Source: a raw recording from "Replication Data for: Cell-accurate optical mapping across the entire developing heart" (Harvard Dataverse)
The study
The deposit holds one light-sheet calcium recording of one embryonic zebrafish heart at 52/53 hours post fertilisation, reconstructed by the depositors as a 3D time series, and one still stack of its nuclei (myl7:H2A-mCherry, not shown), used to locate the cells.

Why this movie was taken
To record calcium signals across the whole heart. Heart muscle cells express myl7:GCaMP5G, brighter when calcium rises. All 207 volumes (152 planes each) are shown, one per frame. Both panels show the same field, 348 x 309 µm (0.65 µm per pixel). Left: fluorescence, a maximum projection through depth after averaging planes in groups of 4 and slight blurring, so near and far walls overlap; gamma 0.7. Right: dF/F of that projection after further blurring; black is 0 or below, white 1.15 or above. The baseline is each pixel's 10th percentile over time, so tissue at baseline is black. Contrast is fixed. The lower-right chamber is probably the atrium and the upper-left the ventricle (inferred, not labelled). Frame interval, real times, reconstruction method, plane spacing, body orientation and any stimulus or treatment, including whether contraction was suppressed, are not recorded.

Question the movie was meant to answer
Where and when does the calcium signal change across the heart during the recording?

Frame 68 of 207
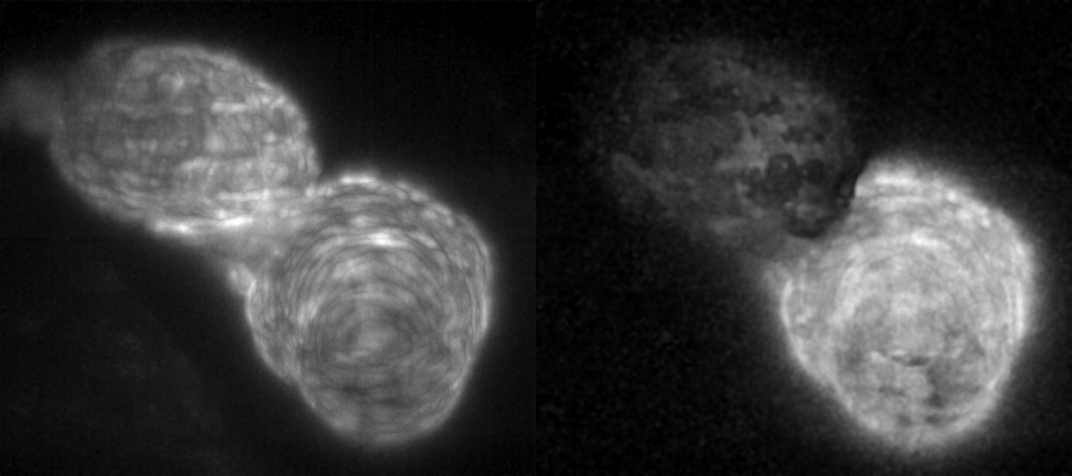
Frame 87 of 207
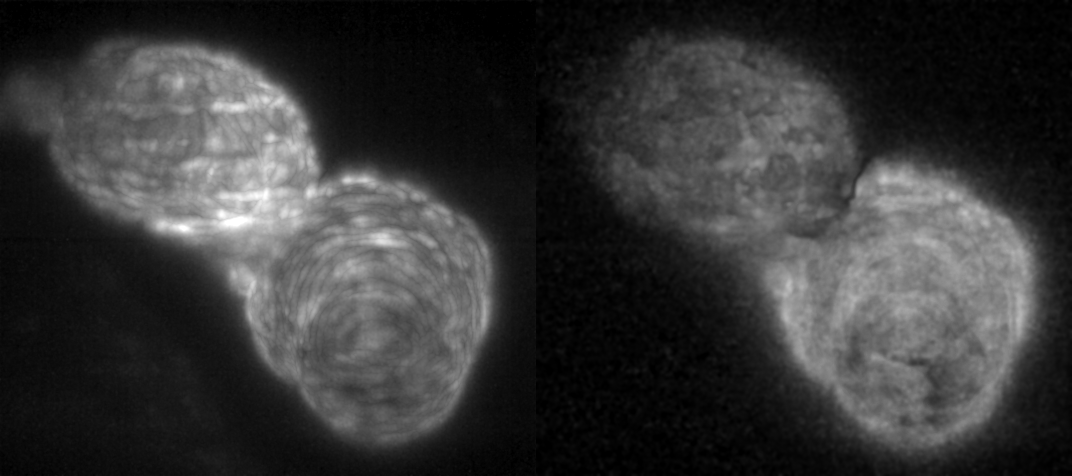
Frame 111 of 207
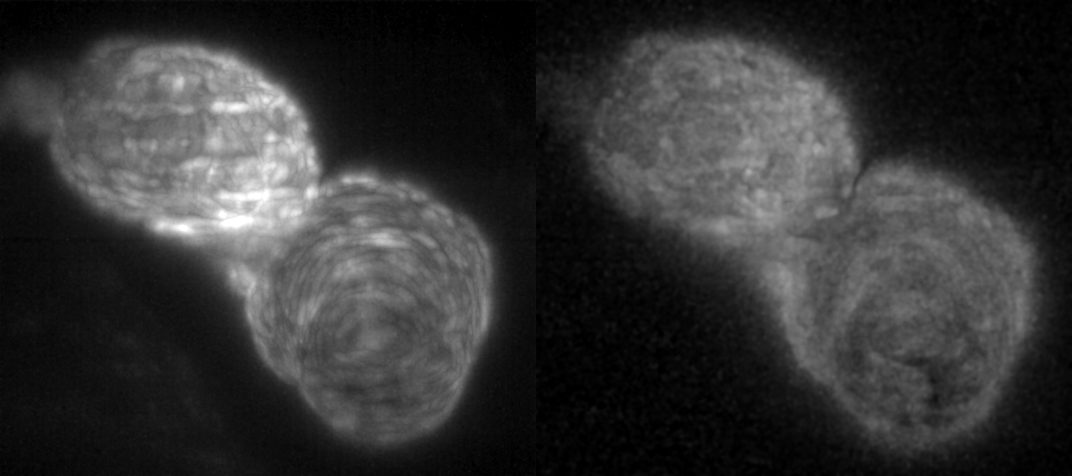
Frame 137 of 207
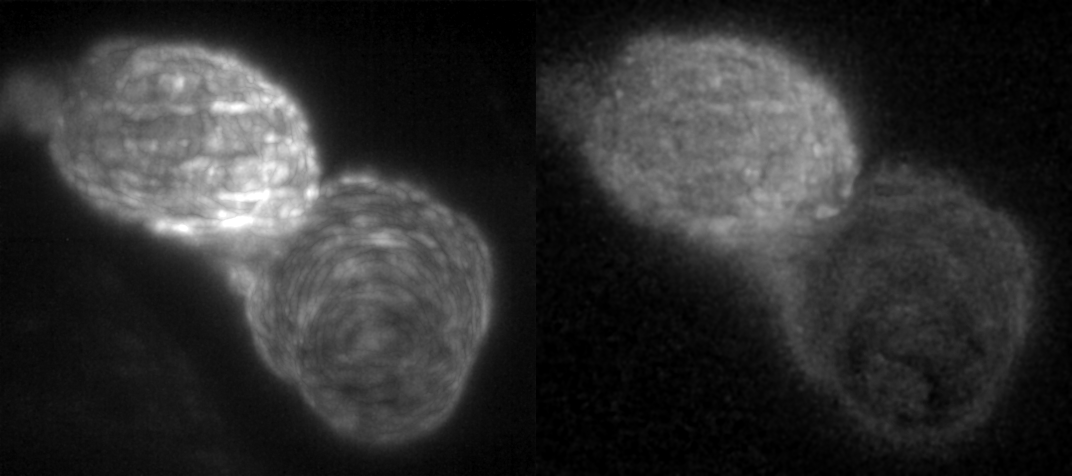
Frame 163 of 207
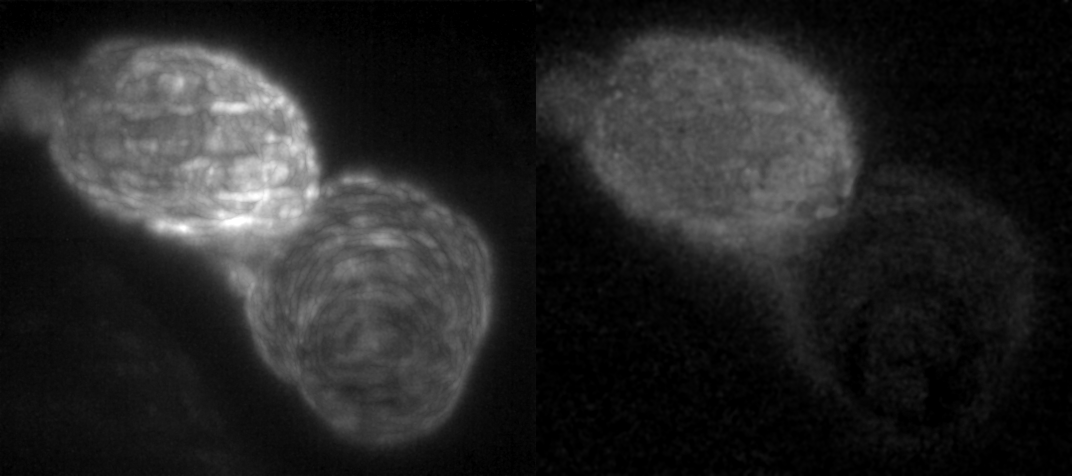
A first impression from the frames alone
Both of the first firing sites of the new beat lie in pockets that recovered early from the previous one. The notes link only the first focus (frames 180-189) to the early-clearing area. In the close-ups a second, separate dark pocket appears on the canal side of the inflow from about frame 59 and stays darker than its surroundings to about 130. The second firing spot of the new beat (frame 189) appears at about the same place. If recovery order mirrors activation order, both sites were also early in the previous beat. This makes a stable two-sided pacemaker region, or a fixed fast link between two sites, more likely than a second spot caught by chance. Alternatives are that these cells simply have short or small transients, or that the wall is thin there. Coincidence is judged by eye from the sheets.

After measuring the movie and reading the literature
First-firing heart inflow spots also recover early
In one embryonic zebrafish heart, the two separate spots at the inflow rim where a new calcium wave first appears were also among the earlier places to fade after the beat before, and were already nearly full when the recording opened on that beat.

What could not be tested comes first. The claim needs single-cell traces in the unprojected volumes, more beats, and a check of timing between planes. Only one projected cycle of one heart is available.

The embryonic zebrafish heart is paced from a ring of cells at the atrial inflow. The reader noticed that both first-firing spots of a new beat sit where tissue had faded early after the previous beat. For the two named spots this is right, 2 of 2. Site A on the far rim starts at frame 180 and site B on the canal side at 186, while the rim between them waits until 191-192. Both places are darker than their surroundings from frame 48 to at least 130. Scaled to its own peak, A falls to half 18 frames and B 12.5 frames before its surroundings, which 0% and 1.5% of 600 random points match.

The likely reason is ordinary: tissue that fires early recovers early. Across the atrium rise and fall run parallel (rho 0.85, slope near 1). A and B do not have brief or weak transients. At frame 1 both already stand at 0.94 of peak, against 0.61-0.82 at later rim points, which supports early activation in the previous beat without relying on recovery. That beat's first foci were not filmed.

Several measurements cut against a neat two-sided pacemaker. At the 5% level two spots near A (C and D) start just before B. Four other places recover before B, and two of them fire later. Only 3 of 8 local onset minima lie in the earliest tenth of recovery, and early onset and early recovery overlap only by 31-46% for the top 1-5% of atrial pixels. Within early tissue, duration is not constant (rho -0.33). Around the rim without the A side, the link between onset and recovery is not beyond chance (7%), although the link with the previous beat's rise is (2.3%). The most conspicuous dark line is weak, late-firing tissue.

The way the movie was made could have produced part of this. Planes were filmed separately and matched, one cycle each. A timing error of about 15 ms in B's planes would advance its rise and fall together, just as early activation would. Maximum projection and four-plane averaging could also join cells at different depths. A is the secure case; B as an independent site is not.

The nearest paper opened is the source itself, PMC5747520, which reports fewer than 10 origin cells in an inflow ring. Discrete Isl1+ groups on the ring are also known. What is left is a consistency check: the named foci are early at both ends of the transient. Pacemaker identity, stability over many beats and a fast link are untested.

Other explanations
1. Short or small transients at A and B: durations 95 and 105 frames and dF/F 1.14 and 1.26 are ordinary, so rejected there, about 5%. It does fit neighbouring dark tissue: (412,375), duration 86, and the low-amplitude dark line. 
2. Plane synchronisation error: planes were filmed separately and aligned by correlation; a shift of about 6 frames (15 ms at 400 Hz) in the planes containing B would advance rise and fall together and produce the result at B. It makes the same prediction as early activation, so no measurement here separates them. About 15% for B. 
3. Different cells or depths overlapping at B: minimum 4-5 um from focus, but a maximum projection can join two depths. About 15%. 
4. More than two early sites in a patchy ring: supported by C and D, which start by 184-188 and recover early; C and D may instead be spread from A. Favoured over a strictly two-sided pacemaker. 
5. Display, thin wall or baseline effect: under 5%; own-peak scaling of the left panel gives the same answer and pockets are not dark at frame 20 (A slightly, 0.93). 
Rivals 2-4 are not exclusive of one another or of the main explanation.

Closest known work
PMC5747520 (opened) is nearest: same kind of heart and the source of these data; it already reports fewer than 10 origin cells in an inflow ring. Left as new: only that two named foci of this recording are also early to recover, a consequence expected from similar transient durations. 
PMC3473062 (opened, passages): Isl1+ pacemaker ring; Isl1 in dorsal and ventral sinoatrial regions at 2 dpf, bilateral Isl1+ groups in adults, earliest adult atrial activation at the labelled area. Same: discrete groups on a ring. Differs: no embryonic recovery map. 
PMC7914448 (opened, passages; review citing Arrenberg 2010, not opened): ring-shaped pacemaker by 48 hpf, narrowing to the inner curvature by 72 hpf. Differs: no recovery at leading sites. 
PMC7770336 (not opened; search result): superior and inferior sinoatrial nodes in adult mammalian hearts; two-site analogue only.

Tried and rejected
Low amplitude at A and B: rejected by own-peak scaling; the same test did flag the dark line (370,362). Short duration at A and B: rejected. Smoothing dependence: none for sigma 2-4 px. Periodic joining as source of the correlation: rejected by the non-periodic test; the seam is a larger change (115) than the steps before and after it (59.6, 84.3). Angular-shift null on the whole rim: 1.7% as strong, but without the A side 7% for recovery, so the rim-wide recovery link depends on the A side. Threshold check: A first at all levels from 5 to 50%, B ahead of the rim between at all levels, but B behind C and D at 5%. Not testable: plane timing, depth overlap, other beats, reporter overlap, ablation.

